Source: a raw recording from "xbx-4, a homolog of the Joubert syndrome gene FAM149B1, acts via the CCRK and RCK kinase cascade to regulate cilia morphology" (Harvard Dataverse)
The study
The authors study XBX-4, the worm homolog of the Joubert syndrome protein FAM149B1, in sensory cilia. The collection holds GFP time-lapses of amphid, phasmid and AWA cilia in wild type and dyf-18 mutants (DYF-18 is the worm CCRK kinase), made for kymographs and particle velocity measurements. All recordings were deposited, including those filed as not moving or discarded, so movement should not be assumed.

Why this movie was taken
It is one of the dyf-18 mutant recordings of AWA, an olfactory neuron with cilia in the head; wild-type AWA movies are the comparison. Grey is XBX-4::GFP, expressed from a gpa-4-derived AWA promoter (promoter and tag order inferred from the file name). Dendrites and tissue autofluorescence may also appear. Live head, single plane, one channel (488 nm), 512 x 512 px, 0.133 µm per pixel; 237 frames, 0.301 s apart, 0 to 71.0 s. No stimulus is recorded; age, immobilisation and orientation are unknown. Gaussian smoothed, fixed contrast, gamma 0.5, so bright spots may clip; no bleach correction. Probably motion-aligned: shifting black edges and whole-image jumps or rotations can be artefacts.

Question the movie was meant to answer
How is XBX-4::GFP distributed in AWA cilia of a dyf-18 mutant, and does any of the signal move along them; if so, in which direction and how fast?

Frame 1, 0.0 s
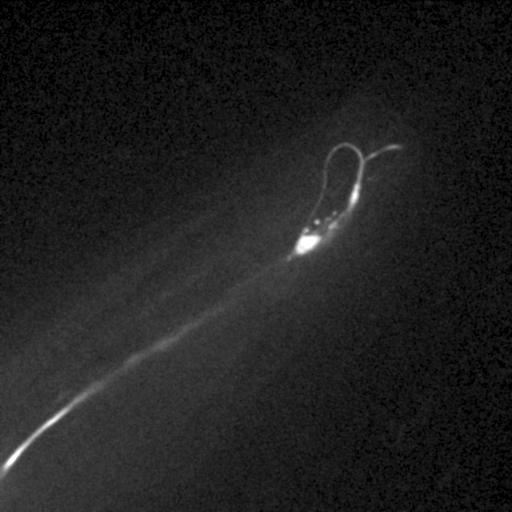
The system is an AWA olfactory neuron, whose dendrite runs toward the nose and ends in sensory cilia that normally branch extensively, providing membrane for odorant receptors. Ciliary proteins are made in the soma, travel up the dendrite and enter at the ciliary base. Within cilia, intraflagellar transport (IFT) moves cargo outward on kinesin-2 motors and back on dynein. In other work, the CCRK kinase DYF-18 acts with the MAK kinase DYF-5 to regulate IFT, axonemal microtubules and cilium length, and their loss simplifies AWA branching. This movie asks where XBX-4 settles without DYF-18 and whether any of it travels.

XBX-4::GFP is most concentrated in a swelling at the dendrite tip, probably the periciliary region. Small puncta lie just beyond it, perhaps vesicles or protein clusters. A thicker process leaves the base, carries an elongated bright accumulation, then divides into a short branch and a thin one that curves back toward the base. XBX-4 therefore still enters the cilium but is unevenly distributed. The few visible branches fit the mutant phenotype, though a single plane can miss others. The dendrite is brighter toward the soma and fades near the cilium; focus may explain this. A still frame cannot show transport.

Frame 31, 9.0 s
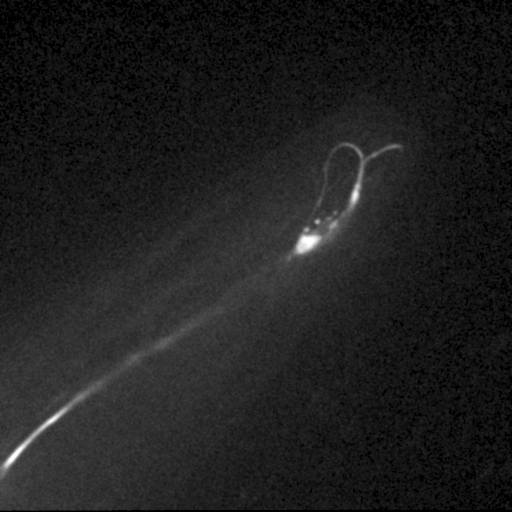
XBX-4 is present in two states in this dyf-18 cilium: large stationary pools, and a small fraction being carried outward along the thin recurving branch. Faint beads of XBX-4 leave the bend and travel down the returning limb at about 0.8-0.9 µm/s. The clearest runs some 9 µm in the first 10 s, from the end of the bend almost to the puncta beside the base. Although it heads toward the soma, this is outward travel along the cilium, because it leads away from the branch point. The speed lies between kinesin-II alone, about 0.5 µm/s, and OSM-3 alone, about 1.3 µm/s (PMC9454703), so XBX-4 is probably riding anterograde intraflagellar transport (IFT).

The basal swelling, its neighbouring puncta and the elongated accumulation keep their positions, so most XBX-4 is not in transit. Local binding or a wider stretch of cilium could hold it, while molecules still exchange with the moving fraction. Neither branch grows or retracts. The whole cilium dims modestly, as bleaching would produce. No bead is seen returning, though fainter dynein-driven cargo could be missed.

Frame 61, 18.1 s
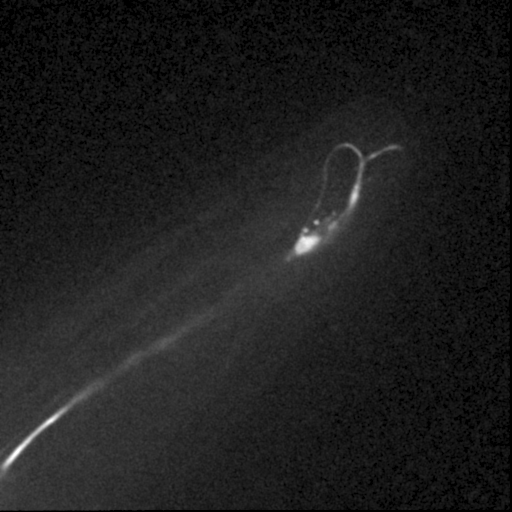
The dyf-18 cilium keeps sending XBX-4 outward along the recurving branch while its main stores stay put. Several successive beads move from the bend down the returning limb between 9 and 18 s. The best defined crosses mid-limb at about 13 s at roughly 0.8 µm/s; others travel at about 0.6-0.75 µm/s. They follow one another at intervals of a second to a few seconds, as separate IFT trains would, and none is seen coming back. Transport therefore continues into a thin distal branch without DYF-18. In wild-type AWA, the IFT protein OSM-6 was seen mainly in the primary stalk and only rarely in thin branches (PMC11593760), so this long limb may be unusual, though the cargo differs.

The basal swelling, the puncta and the elongated accumulation do not creep outward, so they are lasting residents, not slow cargo. Trains may still pass through them unseen against their brightness. All three dim together and the outermost puncta soften, which bleaching or a focus change explains better than export. No moving particle is resolved in the dendrite.

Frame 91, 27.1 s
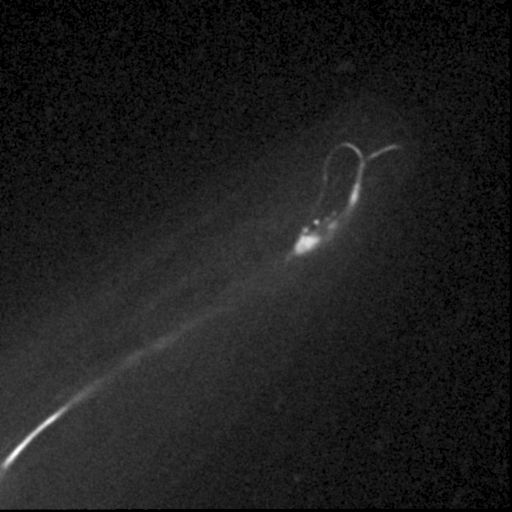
Traffic of XBX-4 along the recurving branch carries on, but the beads are weaker and fewer are resolved. Those that crossed mid-limb before 18 s run on toward the end of the limb, and a further one crosses at about 19 s at 0.75 µm/s. At 27 s the limb looks beaded midway. Such beads fit cargo caught in transit, because this limb has been carrying XBX-4 outward since the start, but not every bead can be tied to one track. The limb itself is dimmer, so the thinner traffic may only be harder to detect.

The basal swelling, its puncta and the elongated accumulation keep their spacing. Freely diffusing protein would even out across a few microns within seconds, so these pools need binding, a locally wider cilium, or a place where moving XBX-4 slows and collects. This movie cannot separate these, since it has no membrane or axoneme marker.

The short branch is fainter where it joins the main process, probably because its root lies slightly out of focus. The basal signal has lost more than a third of its starting value, with no matching gain in the branches, as expected from bleaching with some defocus. Faint specks outside the head come and go, and are probably not XBX-4 from AWA.

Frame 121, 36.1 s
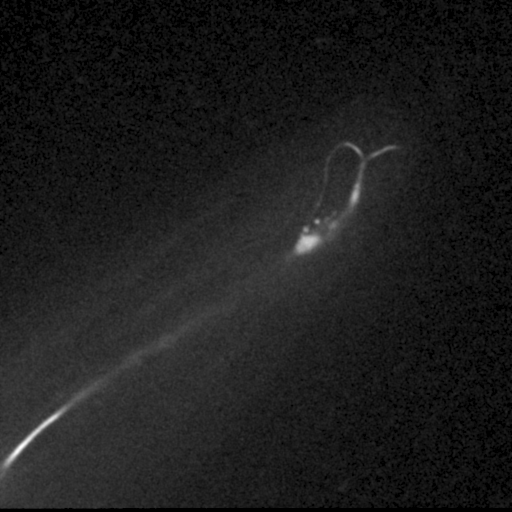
XBX-4 is still being delivered outward along the recurving branch. Two beads cross the middle of the returning limb at about 30 and 31 s, moving at about 0.75-0.8 µm/s toward the limb's far end near the base. The beading seen around 27 s does not persist, in keeping with cargo that moves through. The short branch seems to receive traffic too: a diffuse brightening starts near its root at about 33 s and is already spreading outward at roughly 0.7 µm/s, although this branch is too short for a precise speed. Both daughter branches are therefore probably served by transport from the main process.

Meanwhile the basal swelling, its puncta and the elongated accumulation stay parked, so the bulk of XBX-4 remains resident, and neither branch changes its course. The outer end of the short branch fades, more likely through focus than retraction, since the rest of the branch does not shift.

The root of the short branch stays weak compared with its outer part. The basal swelling is down to about half its starting signal and the accumulation has faded in step. Bleaching or defocus explains that shared loss better than export into the branches.

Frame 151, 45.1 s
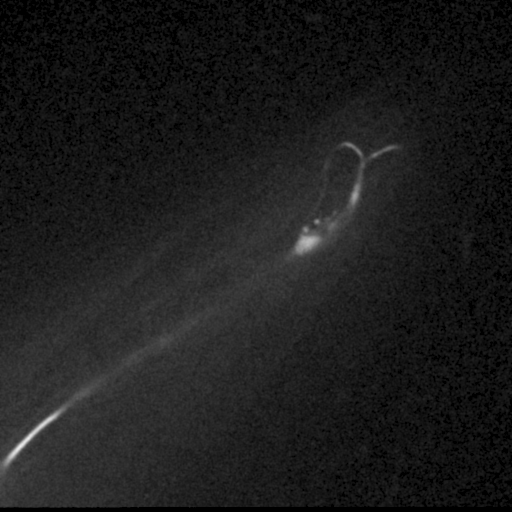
Outward transport of XBX-4 continues in the dyf-18 cilium, although it is close to the limit of what can be seen. Two faint beads cross the middle of the returning limb at about 41 and 44 s, again near 0.75-0.8 µm/s. The brightening in the short branch reaches its outer part by about 39 s. The speed along the limb has not changed since the start, so the motors appear to be working as before. The apparent thinning of the traffic may simply follow the loss of fluorescence, because the limb has faded to roughly half its initial signal.

The returning limb is now much dimmer than the bend. Bleaching alone should dim both by a similar proportion, so the limb has probably tilted out of focus as well. The short branch's root and outer tip are also faint, which fits the same tilt.

The basal swelling, the puncta beside it and the elongated accumulation keep their spacing, still separate from the moving fraction. No bead is seen returning, but dim retrograde cargo would be hard to detect here.

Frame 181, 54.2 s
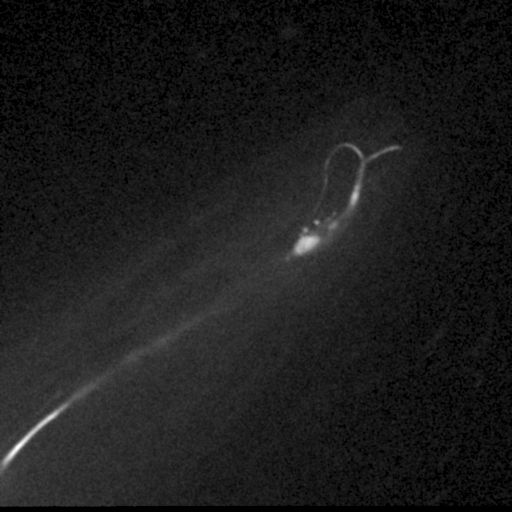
A bright packet of XBX-4 travels outward along the recurving branch during this interval. It leaves the bend at about 46 s, forms the bright stretch in the upper returning limb near 50-51 s, crosses mid-limb at about 53 s and is still advancing at 54 s, at about 0.7 µm/s. It is broader than the early beads and may be several trains close together. Directed transport is therefore still active 50 s into the recording, and the earlier thinning of visible traffic did not mark its end.

At about 53 s the whole cilium brightens within a second: the basal swelling and the elongated accumulation both rise by about 40%, and the root and tip of the short branch reappear. Bleached GFP would not recover like this, and transport could not refill the base and distant branches together, so the focus has shifted. Part of the earlier fading of the pools, the short branch and the limb was therefore defocus and not loss of XBX-4.

The basal swelling, the puncta and the elongated accumulation reappear with their spacing unchanged, so the stationary pools persist alongside the traffic.

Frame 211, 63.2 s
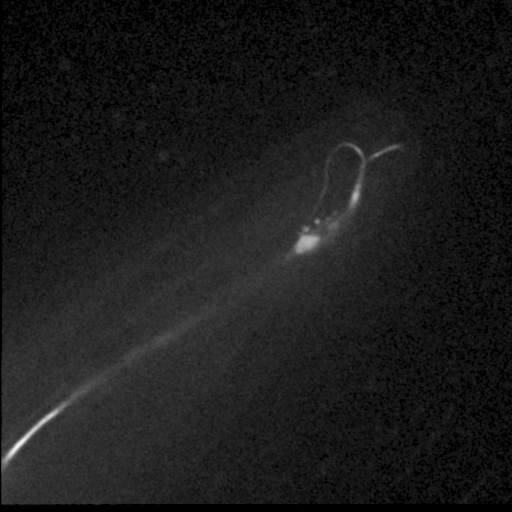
XBX-4 continues to run outward along the recurving branch. The broad packet that was mid-limb at about 53 s moves on toward the limb's far end, reaching it at about 60 s, and another bead crosses mid-limb at about 57 s at 0.75 µm/s. The moving fraction thus covers the whole returning limb, some 10 µm, in about 13-14 s. Because this outward travel leads from the bend toward the base, the limb behaves as the distal continuation of the cilium, with its tip folded back, and not as a separate process growing out of the base.

The basal swelling, the neighbouring puncta and the elongated accumulation keep their spacing through 63 s. They are stable over several such trips, although individual molecules could still exchange with the passing trains. Both branches keep their course.

The short branch's root flickers between weak and nearly absent while the outer branch remains visible. The weak point does not travel, so the root probably sits at the edge of the focal plane, with passing cargo perhaps adding to the flicker. The basal swelling dims again, as bleaching or slow defocus would produce. No bead is seen travelling inward.

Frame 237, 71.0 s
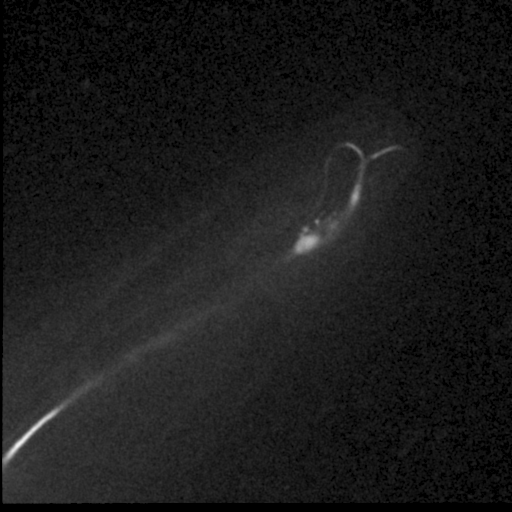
The dyf-18 cilium ends the recording with both XBX-4 populations still present: fixed pools and outward traffic in the recurving branch. One more faint bead crosses mid-limb at about 68 s at 0.75 µm/s. Across the movie, 16 runs along the returning limb average 0.76 µm/s, with a spread of about 0.07, and all lead outward. That consistency suggests a motor on a continuous microtubule track, and the speed fits anterograde IFT by kinesin-2. No inward run stands out, but return cargo could be dimmer, faster or spread over more trains.

The basal swelling, its puncta and the elongated accumulation keep their spacing through 71 s, and neither branch visibly grows or retracts. Transport is therefore not remodelling the cilium on this timescale; it probably supplies or renews a structure already in place.

The limb, puncta and swelling look faint again, and the short branch's root is weak. Because these parts brightened together with a focus shift earlier, defocus with some bleaching is likelier than withdrawal of XBX-4. Whether DYF-18 alters the amount or speed of transport needs comparable branches in wild-type animals.

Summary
AWA detects odorants with cilia at its dendrite tip, whose proteins are made in the soma and must enter through the ciliary base. In other work, IFT carries cargo along cilia, and DYF-18 with DYF-5 regulates IFT and ciliary microtubules. At 0 s, XBX-4::GFP is concentrated in a basal swelling, nearby puncta and an elongated accumulation in the main process about 9 µm away. It also fills a short branch and a thin recurving one.

XBX-4 shows two behaviours. The bright pools keep their positions through 71.0 s, and no branch visibly grows or shortens, so most XBX-4 is bound, confined in wider stretches of cilium, or collected where moving material slows. A fainter fraction moves throughout: successive beads leave the bend of the recurving branch and run outward along its returning limb. Fewer are resolved later, as the signal fades. The pools lose more than half their signal by 51 s. At about 53 s the whole cilium brightens by roughly 40% within a second, which shows that focus, as well as probable bleaching, shaped the fading of the pools, limb and short-branch root.

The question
The movie answers the question largely. XBX-4 is found at the presumed periciliary swelling, in neighbouring puncta, in the main process and in both branches of this dyf-18 cilium. The bright pools do not migrate. A minor fraction does move: 16 runs along the returning limb average 0.76 ± 0.07 µm/s, all outward from the branch point. The clearest cross mid-limb at about 4, 13 and 53 s. Motion in the same direction at about 0.7 µm/s also appears in the short branch and in the main process beyond the accumulation, where paths are too short for a precise speed. This lies between kinesin-II alone, about 0.5 µm/s, and OSM-3 alone, about 1.3 µm/s (PMC9454703), so anterograde IFT is the likeliest carrier, although no motor is marked.

I found no inward run above noise, but dim or fast retrograde cargo could be missed. Transport within the swelling and accumulation is hidden by their brightness, and none was resolved in the dendrite. Two wild-type recordings did not yield a comparably clear long branch, so this movie cannot say whether losing DYF-18 changes the speed or amount of transport; it does show that transport does not require DYF-18.

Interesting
1. The elongated accumulation stays separate from the basal pool (0-71.0 s), while XBX-4 moves outward beyond it. It could mark a microtubule transition, stalled IFT material or simply a wider cilium. Its persistence is clear; its cause is not. Image XBX-4 with membrane, tubulin and IFT markers, then photobleach the spot to measure exchange with the moving trains.

2. The puncta beside the base keep their arrangement, although they blur by 71.0 s. They could be tethered membrane compartments, protein clusters or shed material held by the surrounding glia. I am fairly sure they are not freely moving; their identity is a guess. Membrane, endosome and glial markers, or correlative electron microscopy, would distinguish these.

3. The thin process loops back almost to the base, and XBX-4 runs along it toward that end. In wild-type AWA, the IFT protein OSM-6 was only rarely seen in thin branches (PMC11593760). The limb is therefore probably a long distal continuation of the cilium with its tip folded back, not a separate process arising at the base. The direction is clear; the link to dyf-18 is uncertain. Three-dimensional imaging with microtubule plus-end markers in wild-type, mutant and DYF-18-rescued animals would test this.

